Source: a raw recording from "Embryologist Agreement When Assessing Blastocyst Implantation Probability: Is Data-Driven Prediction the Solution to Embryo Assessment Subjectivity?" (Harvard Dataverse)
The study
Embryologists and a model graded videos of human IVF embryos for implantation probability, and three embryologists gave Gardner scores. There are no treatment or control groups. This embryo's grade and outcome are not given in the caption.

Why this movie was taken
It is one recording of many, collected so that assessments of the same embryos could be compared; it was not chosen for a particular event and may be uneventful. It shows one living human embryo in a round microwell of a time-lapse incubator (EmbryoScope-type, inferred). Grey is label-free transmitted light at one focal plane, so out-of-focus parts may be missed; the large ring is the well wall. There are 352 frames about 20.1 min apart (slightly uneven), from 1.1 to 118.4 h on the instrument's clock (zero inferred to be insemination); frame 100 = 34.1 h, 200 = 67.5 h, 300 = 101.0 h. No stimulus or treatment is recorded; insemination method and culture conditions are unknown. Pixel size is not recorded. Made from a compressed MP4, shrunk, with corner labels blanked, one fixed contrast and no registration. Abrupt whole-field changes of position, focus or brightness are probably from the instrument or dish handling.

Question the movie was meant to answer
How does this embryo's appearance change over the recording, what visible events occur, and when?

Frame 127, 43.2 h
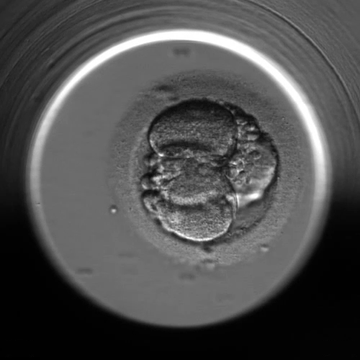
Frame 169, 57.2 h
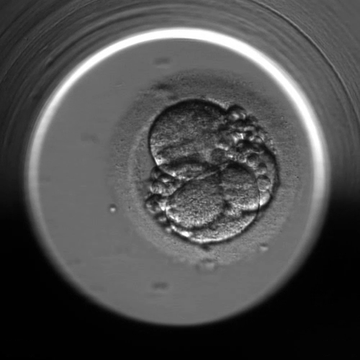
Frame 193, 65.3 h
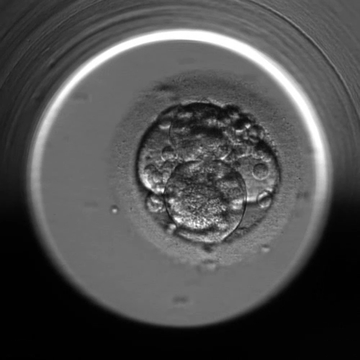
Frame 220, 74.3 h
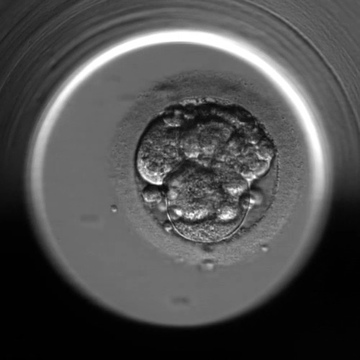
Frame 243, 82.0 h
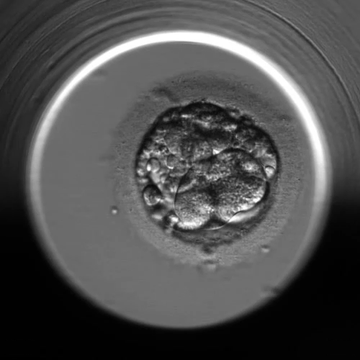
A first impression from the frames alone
The slowest blastomere may be the source of the cells left out of the morula. Seen: the upper and lower cells at 43.2 h are sisters from the left two-cell blastomere. The upper one is replaced by two cells at 58.9 h. The lower one remains a large profile until lobing near 77 h and breakup at 82.3-83.3 h. An oval-plus-crescent pair then lies in the same region, becomes the coarse lowermost group, and stays outside compaction. Inference: if the lower cell really stayed undivided, its cycle was about twice as long as its sister's or longer. Its descendants may be the excluded, vesicle-filled cells, so exclusion would be set by lineage long before compaction. Weak link: the cell mass tilts and repacks at 81-84 h, and overlap could hide an earlier division.

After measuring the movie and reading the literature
One slow early cell; link to excluded cells unproven
In one human embryo, one of the four early cells seems to wait about 39 hours before dividing, against about 17 hours for the fastest cell, but the film cannot show that its daughters are the cells later left out of the compacted ball.

The tests that would decide this claim could not be run: other focal planes at 56-60 h and 81-85 h, nuclear tracking, and scoring across the 143 recordings. What remains is one slow cell in one embryo, and none of two excluded cells securely traced to it.

The late division is probable. The lower cell forms at 42.9-43.2 h, and its rim is followed to 82.0-82.3 h before the region reorganises. The upper cell forms at 41.9 h and divides at 58.6-58.9 h. Apparent cycles are about 39 and 17 h. A frame-change measure that finds the upper cell's division shows no lasting replacement of the lower cell's rim until 244-250.

Several measurements weaken this. The rim changes at frame 174 and edges merge at 170-177. The constant outline diameter of 82-83 px is partly built in by hand-read seeds and barely registers the parent's known division. The lower-arc diameter falls from about 92 to 74-81 px at frames 182-212, as a division might give, before recovering to 88. A division out of the focal plane, or stacked cells, could therefore be missed.

The sister assignment is wrong. The left two-cell blastomere divides into the upper and a rough lower-left cell while the right blastomere is intact. The right blastomere then notches and splits into the right and lower cells, its rim continuing into the lower cell's. That true sister is itself still smooth at about 67 h, so delay may not be confined to one cell. The lobing near 77 h is best read as overlapping neighbours, since the slow cell's rim lies uncleft below it.

Descent is unresolved. Two coarse cells or groups lie outside the compacting mass from about 95 h, in the quadrant the slow cell had occupied. But outlines are replaced within one or two frames at 82-84 h, neighbours overlie that quadrant, and the 'oval' is later bounded by another cell's arc. Descent of at least one is near even odds. Cause is untested; poor cell or chromosome state could produce both delay and exclusion.

None of three other films shows the sequence, and none tests it cleanly: one was not scored cell by cell and has bulging cells after compaction, one hides origins, one ends early.

The record reports none of this; the paper was not obtainable. The nearest result is in mice, where asynchronous third cycles go with uneven compaction. Human partial compaction with delay, related abnormal excluded cells, and division order against fate are known. Only a cell-by-cell human link would be new, and this film does not establish it.

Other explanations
(1) Neither excluded cell comes from B; they come from R or LL: about 50%. For: neighbours' lobes lie in the lower-right quadrant at 226-243 and everything repacks at 244-248. Against: B was the largest in-focus cell there.
(2) B divided unseen near 174-178, or the later circle is another cell or stacked daughters: about 30%. For: rim change of about 0.5 at 174, merged edges, smaller arc diameter at 182-212. Against: a large circle re-emerges at 178, the arc diameter recovers to 88 by 218, and the disturbance coincides with U's division.
(3) Delay and exclusion are both consequences of poor cell or chromosome state: compatible with the best explanation and more economical; untested here. For: many fragments from about 30 h; genome loss in 90% of sampled cells from arrested embryos plus excluded cells in PMC5575028.
(4) R was slow too: its outline is smooth to about frames 198-200 (67 h), at least 24 h. About 60% that delay is not confined to B.
(5) Instrument or display artefact: drift at most 0.5 px and empty-well change 0.001 argue against movement, and every frame is kept, so excerpting did not make it. But the single focal plane could have made it: a division out of focus, or cells overlapping in projection, could look like one undivided cell or like a 'pair'. Compression and shrinking (500 to 360 px) could hide faint boundaries. This is the main limit and is not excluded; it is rival 2 in optical form.

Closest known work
PMC9174281 (passages read): nearest. In mice, 22/34 asynchronous third-cycle embryos did not flatten all blastomeres together, against 39/40 synchronous embryos that did; some cells compact late. Same: asynchrony goes with cells failing to join compaction. Differs: mouse; the passages read do not trace the latest of the four cells to the uncompacted ones; human movies used for synchrony and outcome. Left as new: only the cell-by-cell human link, which this film does not establish.
PMC7571684 (opened): 201 refractile bodies in 143 human embryos; late-dividing blastomeres rarely reach the inner cell mass. Same: human time-lapse, division order against fate. Differs: inner cell mass against trophectoderm, not exclusion.
PMC9883889 (passages read): excluded cells in 83/281 embryos, both patterns in 35; linked to delay and irregular division. Whole-embryo.
PMC10772106 (passages read): excluded-cell morulae in 204/835; abnormal cleavage always gave partial compaction. Whole-embryo.
PMC5575028 (passages read): excluded cells have reduced, closely related chromosome sets from abnormal mitosis, so lineage-linked exclusion is already proposed. Differs: genetics, not cycle length.
PMC13124717 (passages read): cleavage and compaction pattern against live birth.
PMC5081708 (passages read): human blastomere genealogy and cycle lengths; no exclusion in those passages.

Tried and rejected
Upper and lower cells as sisters: rejected from frames 122-127 and the 60-degree kymograph. Lobing near 77 h as B's division: rejected, since B's rim coexists uncleft below the lobes. Outline size as a test for hidden division: inconclusive, because seeds and an 8 px search limit build in constancy, the known parent division is poorly detected, and the arc fit ranges from 74 to 107 px. Tracing B's daughters through 244-248: not resolvable at 20 min in one plane. Drift: rejected. Other movies as replicates: no clean test.

